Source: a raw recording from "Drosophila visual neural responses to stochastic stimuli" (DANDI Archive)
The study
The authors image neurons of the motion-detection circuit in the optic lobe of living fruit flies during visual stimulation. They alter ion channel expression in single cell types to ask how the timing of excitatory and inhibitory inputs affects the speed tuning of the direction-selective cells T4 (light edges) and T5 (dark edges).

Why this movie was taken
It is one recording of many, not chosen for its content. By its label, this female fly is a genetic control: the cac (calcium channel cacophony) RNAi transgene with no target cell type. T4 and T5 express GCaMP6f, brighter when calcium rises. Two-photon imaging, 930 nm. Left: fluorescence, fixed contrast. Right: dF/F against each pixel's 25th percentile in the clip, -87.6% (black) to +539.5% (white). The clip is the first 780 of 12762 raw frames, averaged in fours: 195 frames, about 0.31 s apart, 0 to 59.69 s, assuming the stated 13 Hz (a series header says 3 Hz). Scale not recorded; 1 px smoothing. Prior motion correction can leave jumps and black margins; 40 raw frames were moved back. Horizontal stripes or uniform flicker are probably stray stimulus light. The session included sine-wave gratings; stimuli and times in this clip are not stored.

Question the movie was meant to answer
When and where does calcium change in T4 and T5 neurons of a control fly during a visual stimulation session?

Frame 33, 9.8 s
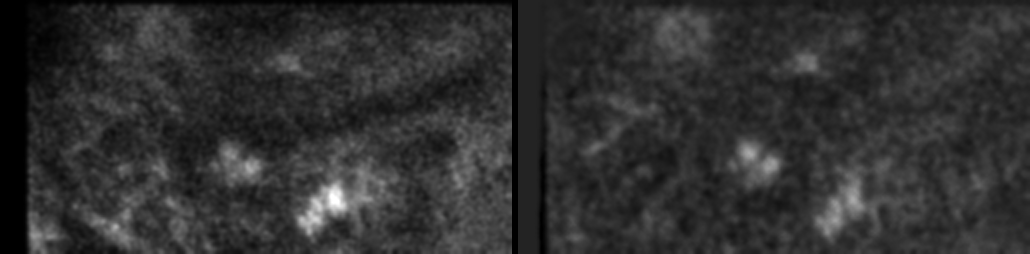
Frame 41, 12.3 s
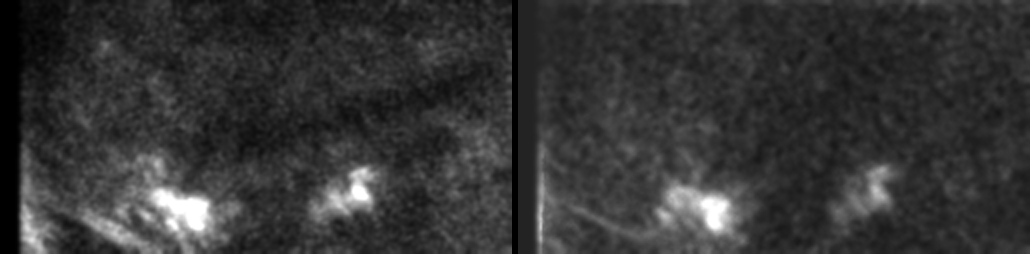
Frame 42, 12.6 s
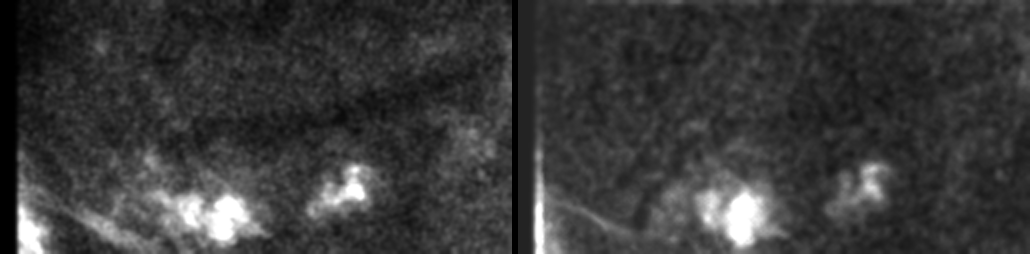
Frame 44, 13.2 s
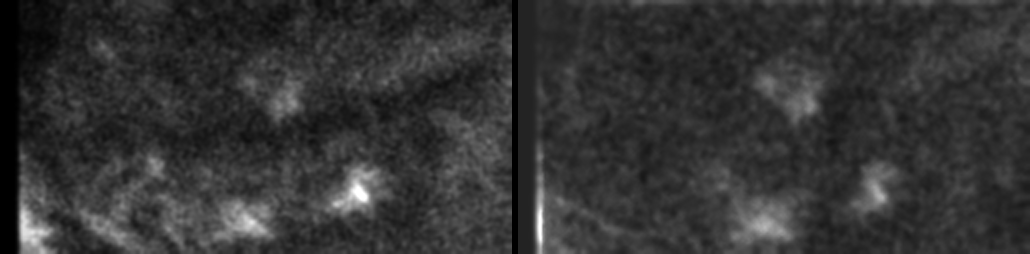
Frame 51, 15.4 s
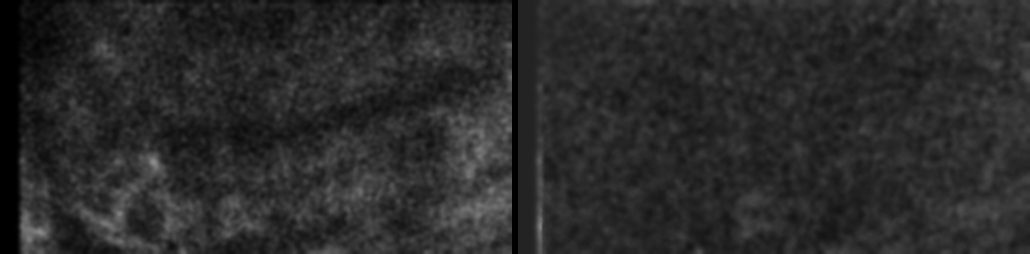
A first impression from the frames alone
One cluster answers at roughly 24-25 s intervals, in episodes containing opposite sweeps. Seen: the same elongated beaded shape appears at 9.8-10.2, 33.5 and 58.5 s, about half the 49 s repeat apart. The first episode contains an outward sweep and the second a margin-ward one. Its response in the second is weaker but clear and lasts over a second. Known: a group of T4/T5 neurites sharing one preferred direction should respond much less to the opposite direction. Inference: the cluster may mix cells with different preferences, respond to motion along another axis or to a component common to both episodes, or be weakly direction-selective. It is a good site for measuring selectivity in this control.

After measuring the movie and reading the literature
Mixed patch answers several visual stimulus phases
In one control fly, a patch of motion-detecting nerve endings brightened strongly three times, about 24 s apart, on a timetable shared with five other flies; its two ends follow different time courses, so it probably blends several cells, but what it was responding to is not recorded.

The decisive test cannot be run: no stimulus times are stored and single terminals are not resolved, so this clip cannot establish direction selectivity. The source paper could not be opened either.

T4 and T5 report motion of light and dark edges, and terminals sharing a direction lie in the same layer (PMC5582866). The first reader saw one cluster answering at roughly 24-25 s intervals, during episodes containing opposite sweeps.

The recurrence is real in 3 of 3 named episodes, in one patch of one fly, with onsets at 8.9, 33.2 and 56.3 s and peaks far above rest. Shape matching alone is not specific, but only these three rises are large. The timetable is shared with 5 of 5 other flies, though less tightly aligned in one. I infer a common sequence of four blocks of about 12.2 s. Elsewhere in the lower band, activity moves outward in the first two blocks and toward the margin in the last two, with the third noisy.

The patch does not behave as one uniform unit. Its left end declines before its right in 2 of 2 complete episodes, and a second spatial component holds 10.7% of the variance in the first. Smaller responses occur at 20-27 and 36-40 s, partly confounded by movement and a neighbour.

However, my first explanation, that different beads carry the two episodes, did not survive. Without displaced frames, episode 2 resembles early and late episode 1 equally (r 0.52 and 0.54). Two components learned from episode 1 explain 88% of episode 2, and 93% of smoothed pixels pass threshold in both. Only late episode 2 is distinctly like late episode 1 (0.71 against 0.14). A blend of T4 and T5 terminals, of one or several preferred directions, remains the likeliest account, at about 65%; weak selectivity or another motion axis is possible and not tested.

Could processing have made it? Averaging four frames and smoothing blend neighbouring terminals and could inflate shared pixels; a single optical plane cannot separate overlapping ones. Earlier motion correction leaves displaced frames inside episode 2, yet the response is visible before and after them. The 60 s excerpt includes little more than one cycle and truncates the third episode. None of these readily creates the three main events.

Block overlap between the first and third blocks exceeds chance more in this movie (76% against 54%) than in the other five, so this fly's field may itself be less cleanly divided, or brighter overall.

The nearest opened work, PMC8769539, separates terminals by direction, contrast and timing before measuring selectivity. Nothing here adds to that beyond an example of why it is needed.

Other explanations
1. Same preferred direction, both polarities (T4 and T5 terminals share a layer by direction, PMC5582866). For: same beads and same left-then-right decline in both episodes. Against: sweeps elsewhere run oppositely. Untested. About 35%, within the blend explanation.

2. Mixed preferred directions, unresolved. For: opposite sweeps. Against: bead patterns of the two episodes overlap strongly (r 0.52 and 0.54 after the resting pattern is removed, against reliability 0.71). About 20%, within the blend explanation.

3. Weak direction selectivity, an orthogonal motion axis, or a component common to both episodes. For: shared beads; median pixel index only 0.21. Against: the end-to-end difference in timing argues against a purely simultaneous flash response, though not against weak selectivity. About 25%.

4. Motion, focus or stray light. For: frames 111-112 contain displaced data, registration correlation falls to 0.47. Against: the rise is visible in frames 109-110 and persists in 113-114; local bead structure. About 5% for the main events, more for the 25 s and 37 s bumps.

5. Spontaneous rhythm. Against: shared timetable. About 2%.

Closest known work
Nearest: PMC8769539 (opened, passages). Same: GCaMP6f in T4/T5 axon terminals, ON and OFF edges, terminals separated pixel by pixel by direction index, contrast index and timing, with pixels below contrast index 0.2 rejected to obtain clean T4 or T5 responses. Differs: known stimuli, single terminals. Left as new: nothing beyond one unsorted example without stimulus times.

PMC5582866 (opened, passages). Same: T4 and T5 subtypes share layers by direction. Differs: selectivity measured with known stimuli.

PMC5047565 (opened, passages). Same: local lobula plate regions respond to particular directions. Differs: grating directions known; no half-cycle recurrence.

PMC13211874 (opened, passages). Same: terminals sorted by edge responses; blocking C2 or C3 reduced direction selectivity. Differs: manipulated inputs.

PMC9474608 (source, could not be opened).

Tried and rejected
Phase-correlation registration failed on a software argument; a bounded normalised search replaced it.

Raw high-pass bead correlation was uninformative because the resting pattern alone gave 0.6-0.7, so it was regressed out; A1 (8.9-10.5 s) against its 48 s repeat then gave 0.82, reversed pixel order -0.02.

Dropped after recheck: 'episode 2 resembles late, not early, episode 1' (0.65 v 0.40). Without displaced frames it is 0.54 v 0.52. A smaller claim survives: early episode 1 matches its repeat better than episode 2 (difference CI 0.19 to 0.40), but lower reliability in episode 2 contributes to that.

Also against separate beads per episode: the 36.9-39 s response carries early-episode-1 beads (r 0.68 and 0.76 with its repeat), although that window includes spill from a neighbour.

Sweep direction inside the patch was unusable: slopes +18.4, +2.7, -5.2 ms/px depending on window.

Block co-activation does not show the main movie is at chance: 76% against 54%. My earlier wording was too strong.

The SVD does not count cells; movement can add components.

